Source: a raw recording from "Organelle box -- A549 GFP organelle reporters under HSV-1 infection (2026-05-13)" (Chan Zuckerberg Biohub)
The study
Live A549 human lung adenocarcinoma cells, each well carrying one GFP-tagged organelle marker, are left uninfected or given mCherry-tagged herpes simplex virus 1 (HSV-1) at MOI 3 and imaged on a spinning-disk confocal every 3 h. The collection pairs organelle reporters with label-free phase, a nuclear stain and a viral signal.

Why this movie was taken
It is one of 16 fields of the infected LAMP1 well (B3); 9 fields of an uninfected well (A3) are the control. It was not chosen for what it shows and may be uneventful. Four panels of one field: top left, GFP-LAMP1 (a marker for lysosomes), maximum projection that may not span the whole cell depth; top right, label-free phase, one plane; bottom left, viral mCherry, which fills infected cells, one plane; bottom right, Hoechst (DNA), one plane. Eight frames, at 0, 3, 6, 9, 12, 15, 18 and 21 h after virus was added; 0.352 µm per pixel. Fluorescence is reduced in size, at gamma 0.7 with fixed contrast, and bright parts can saturate. There is no bleaching, drift or focus correction. Cells can move, divide or detach unseen between frames.

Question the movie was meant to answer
Do the LAMP1 signal, cell shape, nuclei and viral mCherry change over 21 h after virus is added, and if so when and in which cells?

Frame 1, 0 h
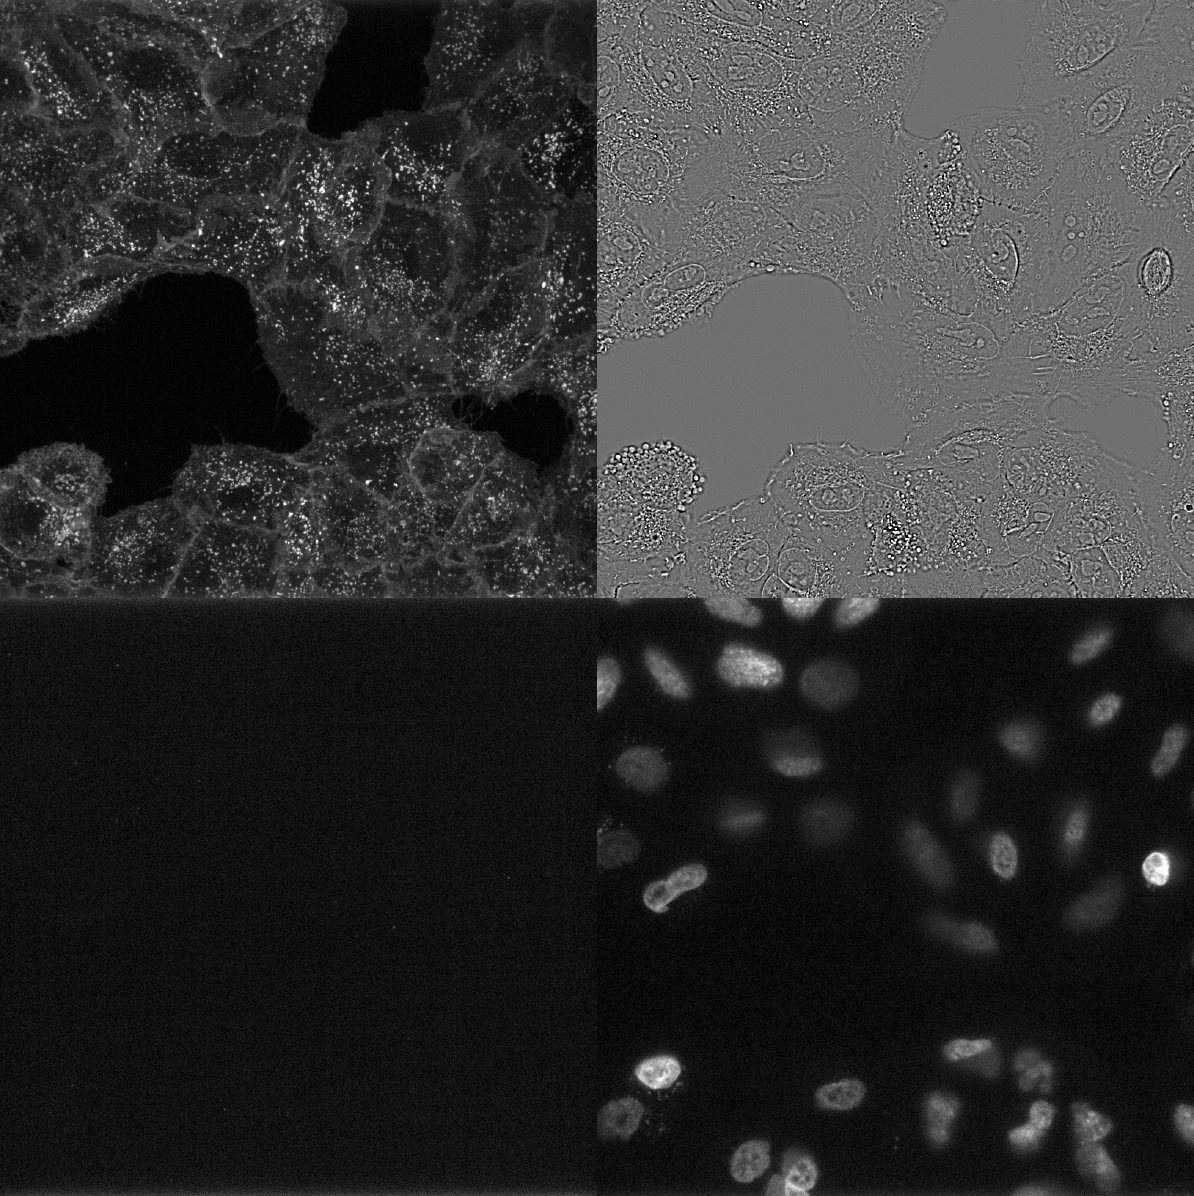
These A549 cells form a nearly confluent epithelial sheet, flat and spread, in which each cell runs a lysosomal system that degrades endocytosed and autophagic cargo. LAMP1, a glycoprotein of the late endosome and lysosome membrane, marks these compartments as hundreds of separate puncta, often denser on one side of the nucleus. A fainter LAMP1 signal outlines cell borders and the fine protrusions at free edges; probably some of the tagged protein passes through the plasma membrane on its way to lysosomes, as overexpressed LAMP1 often does.

HSV-1 is known to fuse its envelope with cell membranes, send its capsid along microtubules to the nucleus and express its genes there in successive waves. At MOI 3, about 95% of cells would nominally receive an infectious particle. The experiment asks when each cell makes viral mCherry, and whether its lysosomes, adhesion and nucleus change with it.

At 0 h no cell shows mCherry, as expected before viral gene expression, so this frame is the baseline. Most nuclei are oval with visible nucleoli. The sheet already varies: a few nuclei are lobed, some cells are heavily granular or blebbed, and two cells have a small, Hoechst-bright nucleus, perhaps dying: a compact cell at the right and a blebbed cell on the lower edge of the large gap. Such features cannot later be credited to the virus.

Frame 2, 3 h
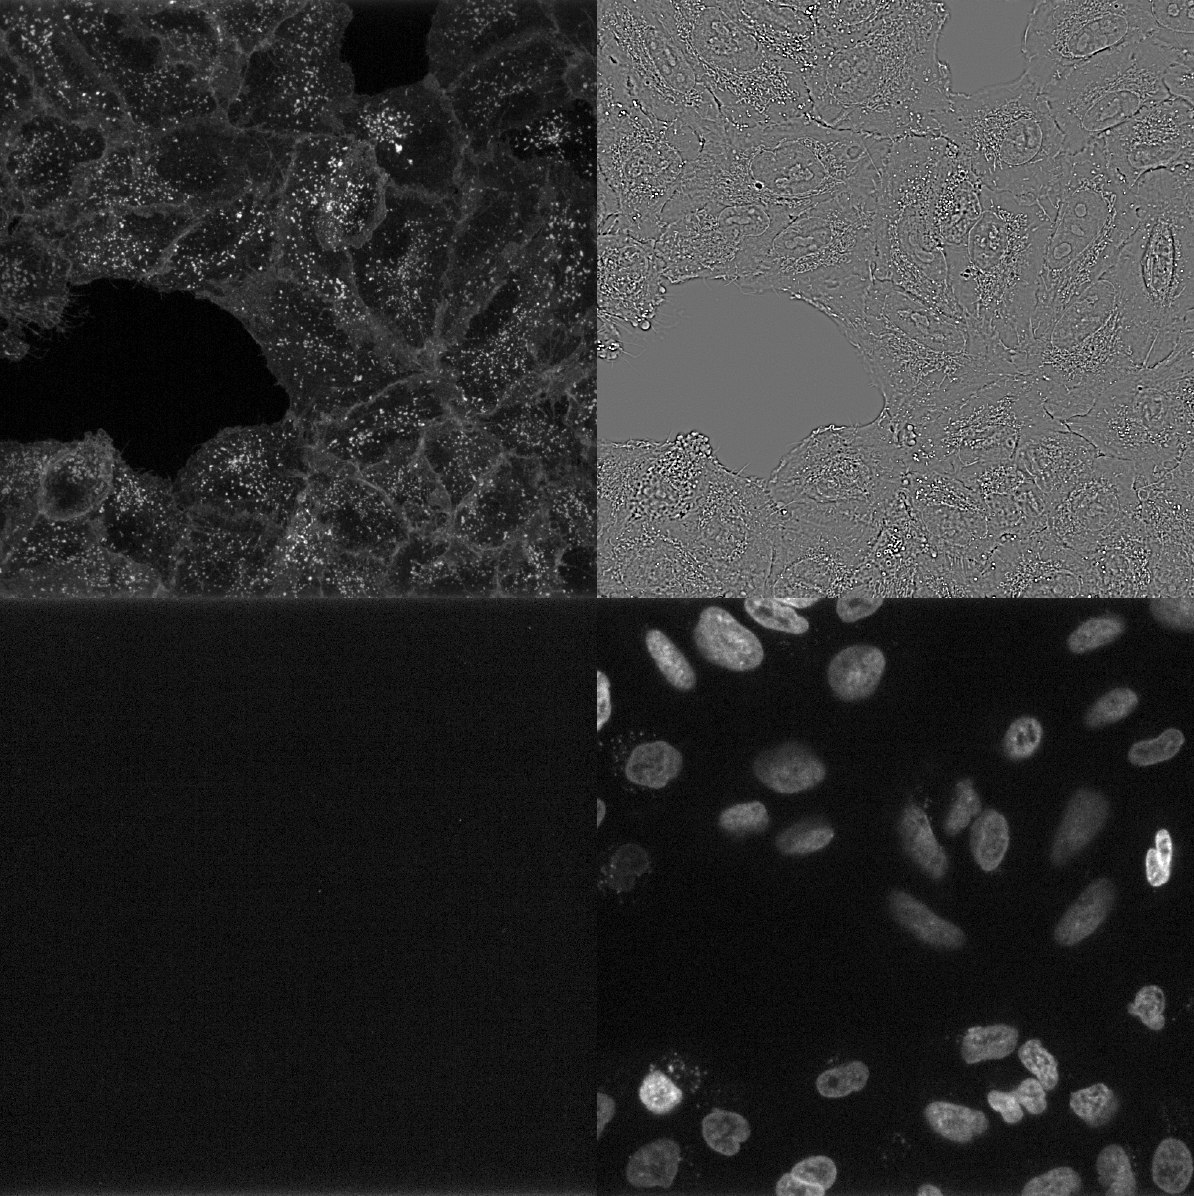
The sheet is still behaving like a healthy migrating epithelium, with no sign yet of viral gene products. No cell has detectable mCherry at 3 h. Incoming genomes may already be in nuclei and expressing early genes, but the reporter would still have to be made, mature and accumulate, so its absence does not mean cells are uninfected.

Cells at the free edges spread into open space: the small gap on one side of the sheet has closed and the two larger ones have narrowed, which needs working actin protrusion and adhesion. Lysosomes remain scattered LAMP1 puncta; in one cell bordering the upper gap they gather into a bright cluster beside the nucleus, within ordinary variation.

The compact cell I called perhaps dying has instead lengthened, and its Hoechst-bright nucleus now looks two-lobed, so death is less likely. Most other nuclei look sharper and more textured, probably because the focal plane moved rather than because chromatin changed.

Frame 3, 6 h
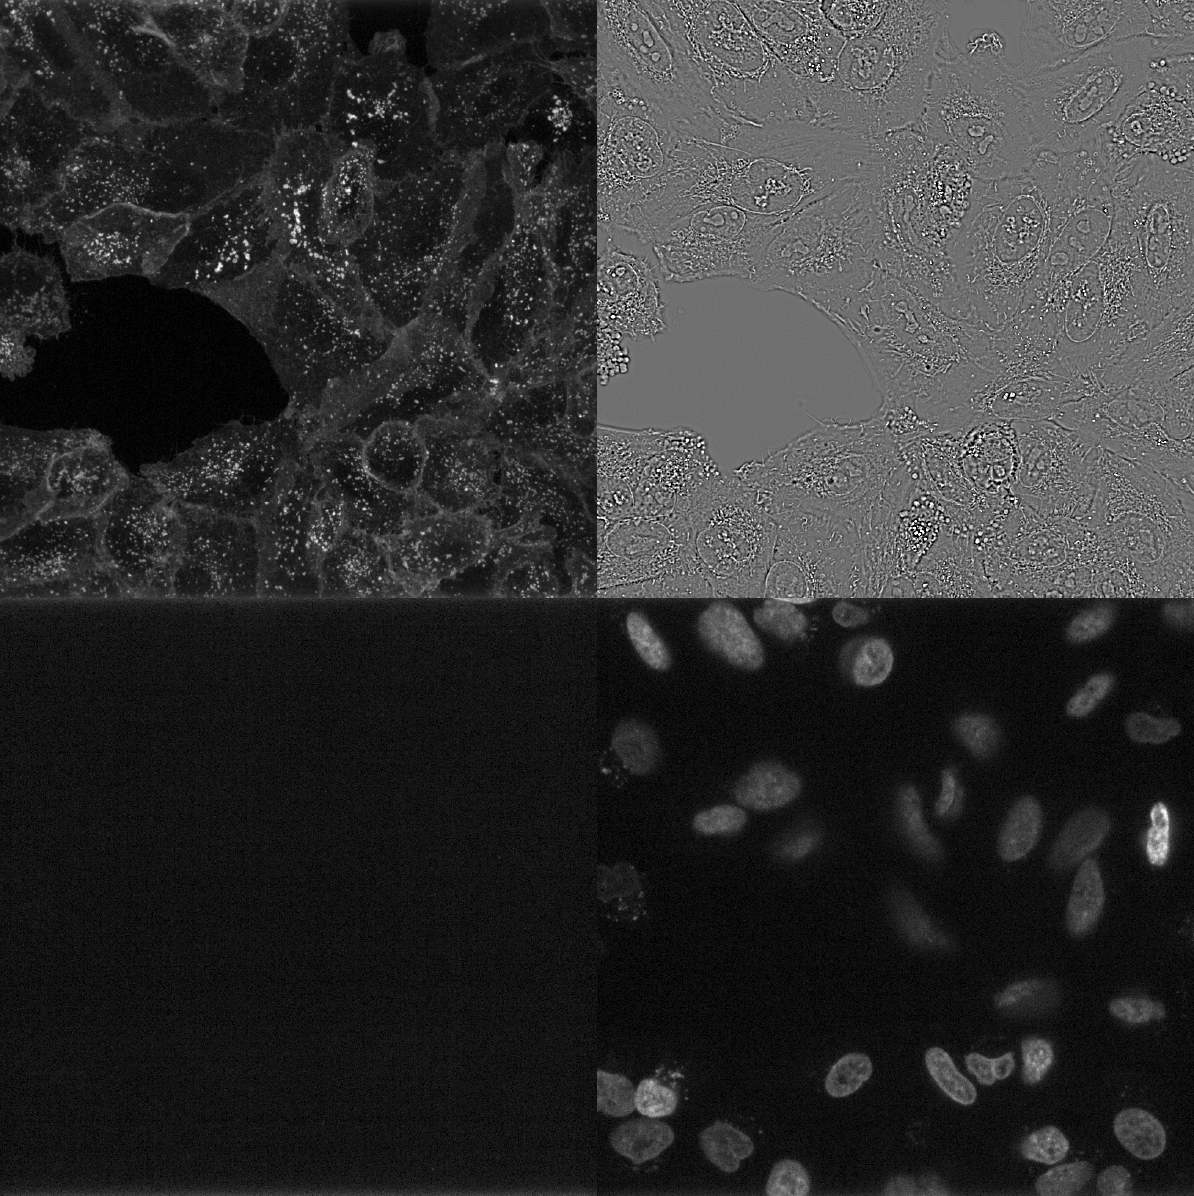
The infected sheet as a whole is still closing its gaps, but some cells are now contracting, and cell shape, lysosome arrangement and nucleoli are changing before any viral mCherry is detectable. The cell at the side of the large gap has pulled away from the sheet, opening a new cleft. Elsewhere several cells are more compact and granular, with sharper LAMP1 outlines, and one in the lower sheet has become strongly blebbed. Early HSV-1 infection can weaken adhesion and reorganize actin, but ordinary movement or stress could do the same, and the absent reporter cannot tell them apart.

The nucleoli give a more specific hint. In phase, several nuclei, including one near the centre and one at the upper left, now hold clusters of small bright granules where 3 h showed smoother bodies, while other nuclei keep compact nucleoli. HSV-1 is known to redistribute nucleolar proteins (PMC3019417), so these may be infected cells ahead of their reporter; focus could add to the effect.

In a few cells beside the nucleus near the centre, LAMP1 puncta have become larger, brighter clumps, probably through clustering or fusion of lysosomes, though most cells keep dispersed puncta.

A few nuclei have a smooth interior and brighter Hoechst rim. Chromatin pushed outward by viral replication compartments is one possibility, but many neighbours are blurred, so focus limits that reading.

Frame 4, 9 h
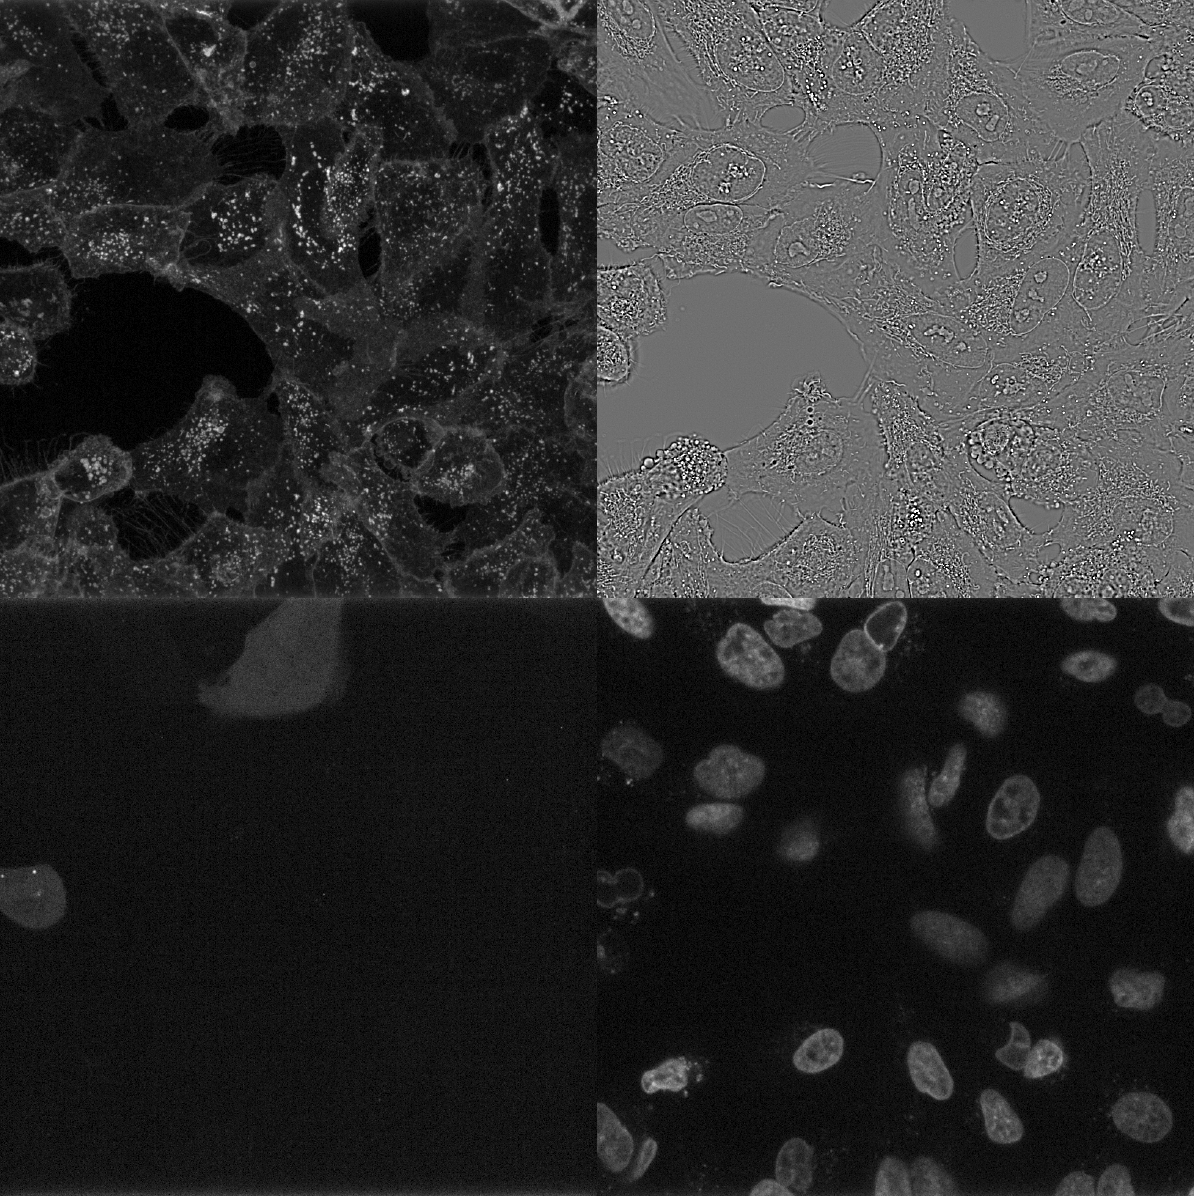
Two cells have now accumulated enough viral mCherry to detect clearly, so productive gene expression becomes visible between 6 and 9 h. One is the cell beside the large gap that had already pulled away by 6 h, so its contraction came before detectable reporter. The other is a granular cell at the top of the field; the cell to its left is just above background, a faint third. Each clear positive contains a nucleus with a hollow Hoechst interior and a bright rim, which fits chromatin pushed to the envelope by viral replication compartments and strengthens my 6 h suggestion. The nucleus near the centre with granular nucleoli at 6 h now shows dark patches and a sharper rim in a cell with at most a trace of mCherry, possibly an earlier stage of infection; the faint upper-left cell's nucleus is patchy too. The top cell's second nucleus has nearly even chromatin but clumped, granular nucleoli.

Meanwhile local cohesion is failing: clefts have opened between many reporter-negative cells, spanned by LAMP1-positive retraction fibres where membrane stays anchored, although total open area has not yet grown. Early infection below detection could drive this, but so could general stress. Near the lower edge of the large gap, the blebbed cell whose nucleus was already Hoechst-bright at 0 h has rounded and its nucleus is irregular. Lysosomes remain mostly punctate, including in the mCherry cell at the top.

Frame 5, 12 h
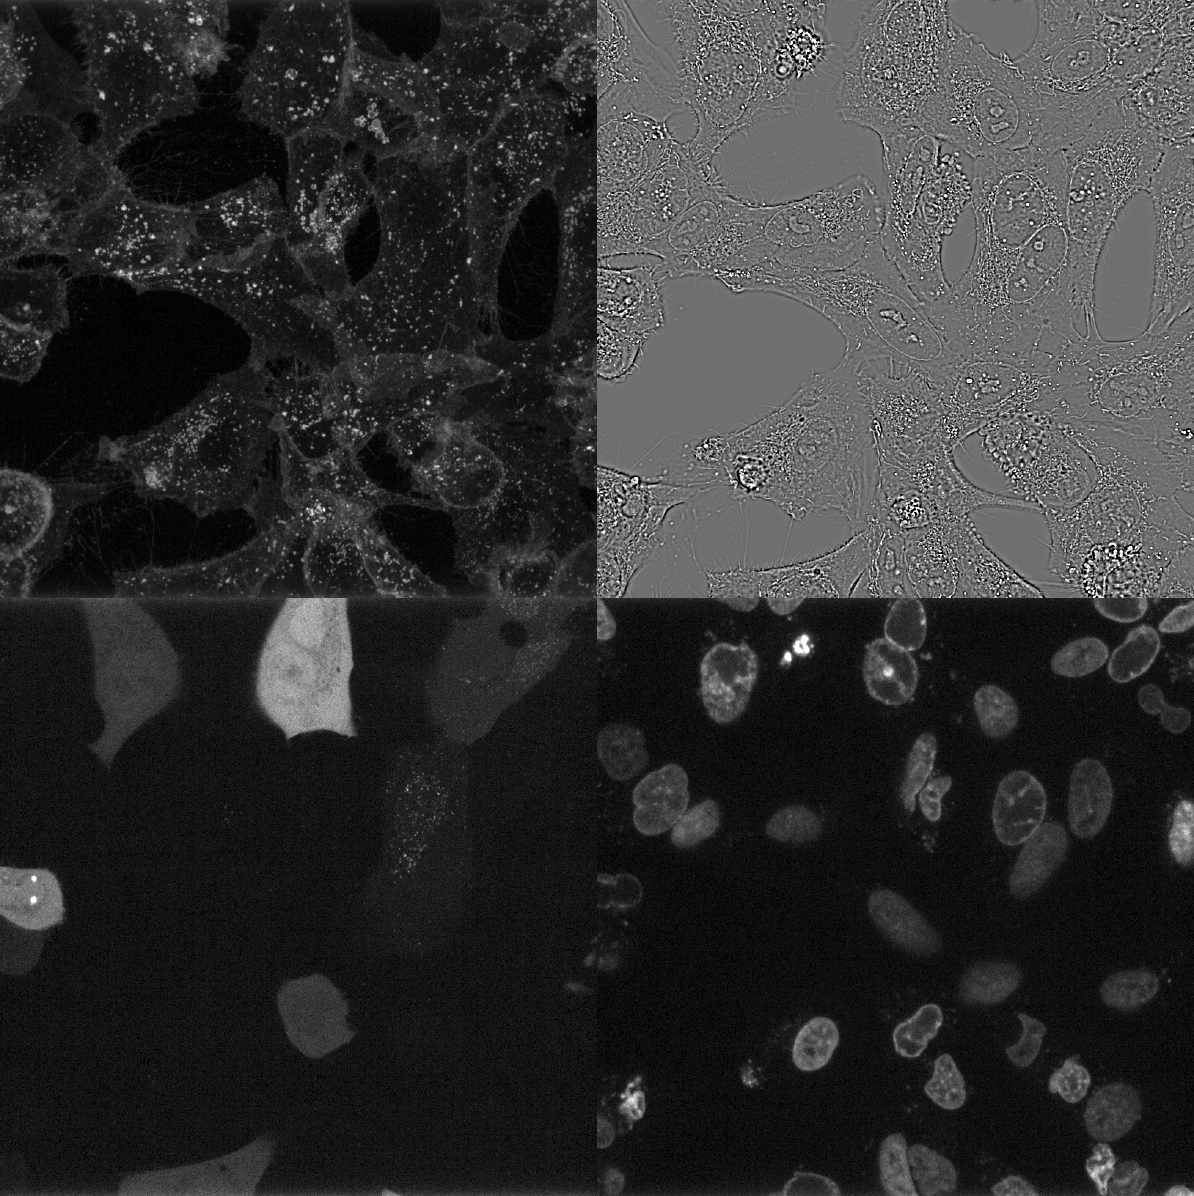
Productive infection is now spreading through the sheet asynchronously: viral mCherry is detectable in about eight cells, up from two clear ones. Both early cells have brightened strongly, so they are still accumulating viral product. The top one contains two nuclei; the one whose chromatin looked ordinary at 9 h now has dark voids too. Most newly positive cells also have hollow or patchy, rimmed nuclei, strengthening the replication-compartment reading. The central nucleus I suspected at 9 h now lies in a cell with faint mCherry and scattered puncta, which could be tagged viral particles or reporter in vesicles. Two bright foci over the nucleus of the gap-side cell have grown; assembly sites or aggregates are both possible.

Clefts keep widening, including between reporter-negative cells, and open area has now grown by roughly half. Beside the upper-left positive cell, a mCherry-negative cell has apparently collapsed into condensed DNA fragments, probably apoptosis, with or without undetected infection. At the lower edge of the large gap DNA is also breaking up without mCherry: an irregular, fragmented Hoechst-bright nucleus lies near the lower-left border, probably that of the cell already abnormal at 0 h, and a small refractile body nearby holds DNA fragments. LAMP1 stays punctate, but lysosomes in the two top positive cells look fewer and larger, suggesting fusion or swelling.

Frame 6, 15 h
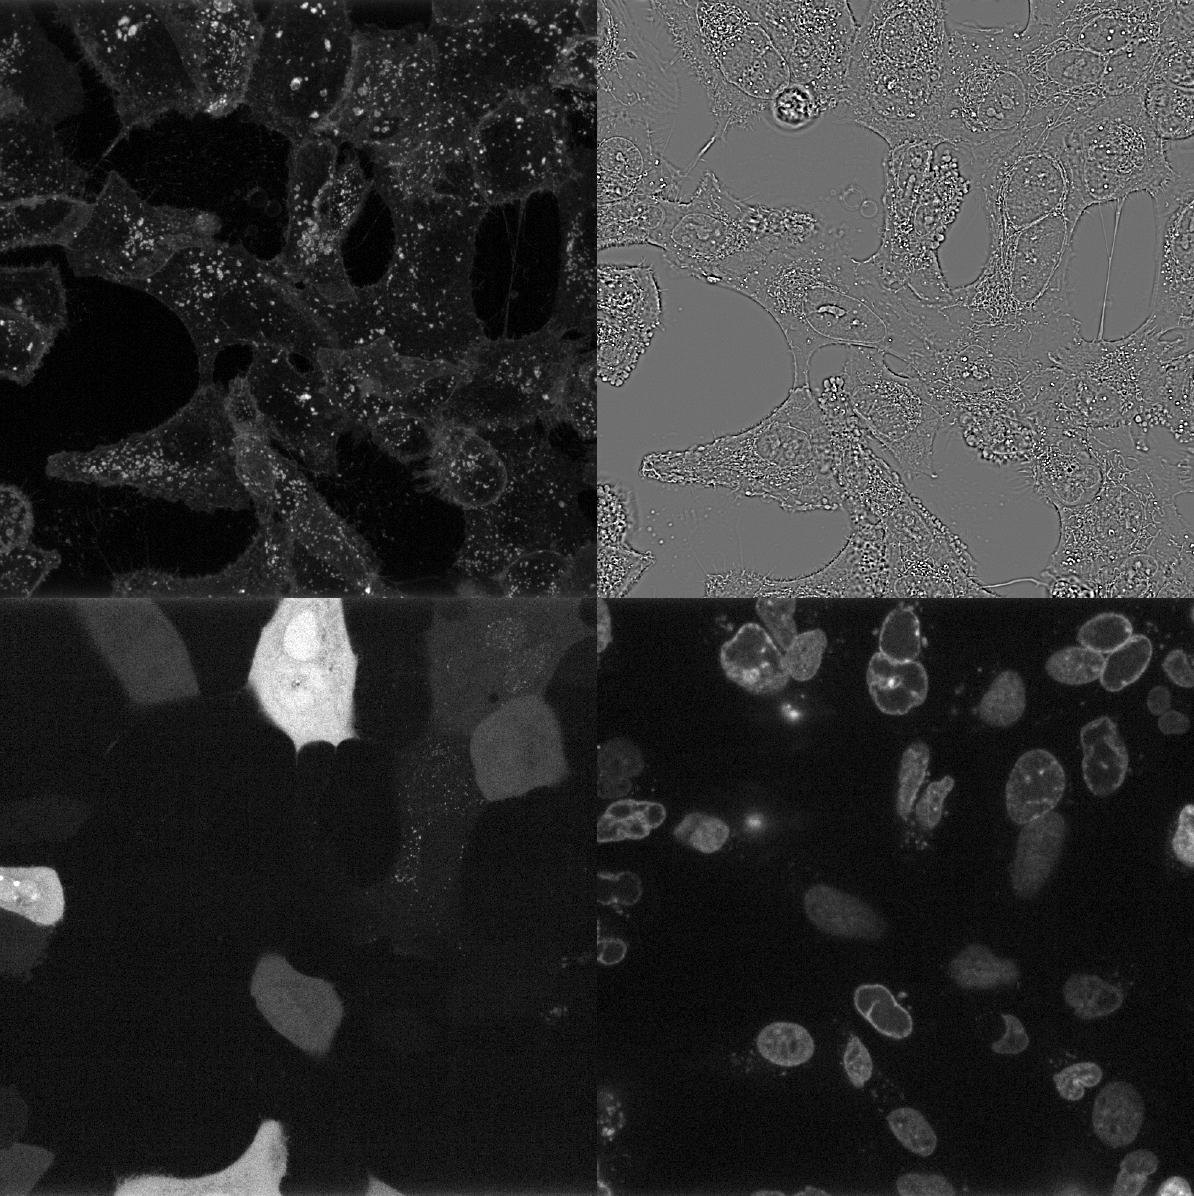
Late-infection nuclear change and viral mCherry are now appearing together in newly recruited cells. The compact cell right of the centrally suspected one had no clear mCherry and a fairly even nucleus at 12 h; it is now clearly positive, its nucleus irregular and hollow with a chromatin rim. A cell at the left turns faintly positive over a nucleus now full of voids. Both nuclei had carried granular nucleoli since 6 h, so nucleolar change preceded detectable reporter by about 9 h. Chromatin probably yields to growing replication compartments as viral expression rises.

Progress is uneven: the top and bottom-edge cells brighten strongly, while the punctate central cell's diffuse signal barely rises. In the top cell, one hollow nucleus is about a quarter brighter in mCherry than the cytoplasm, suggesting nuclear accumulation; the other nucleus barely exceeds it. LAMP1 there has consolidated into fewer, larger bodies, supporting lysosome fusion or swelling.

Retraction continues. Below the upper gap, a reporter-negative cell has probably died: the nucleus it had at 12 h is replaced by a compact, out-of-focus Hoechst-bright spot beside a blebbed projection, and rounded LAMP1-rimmed vesicles lie in the space it has left. The fragmented cell above persists as a rounded remnant.

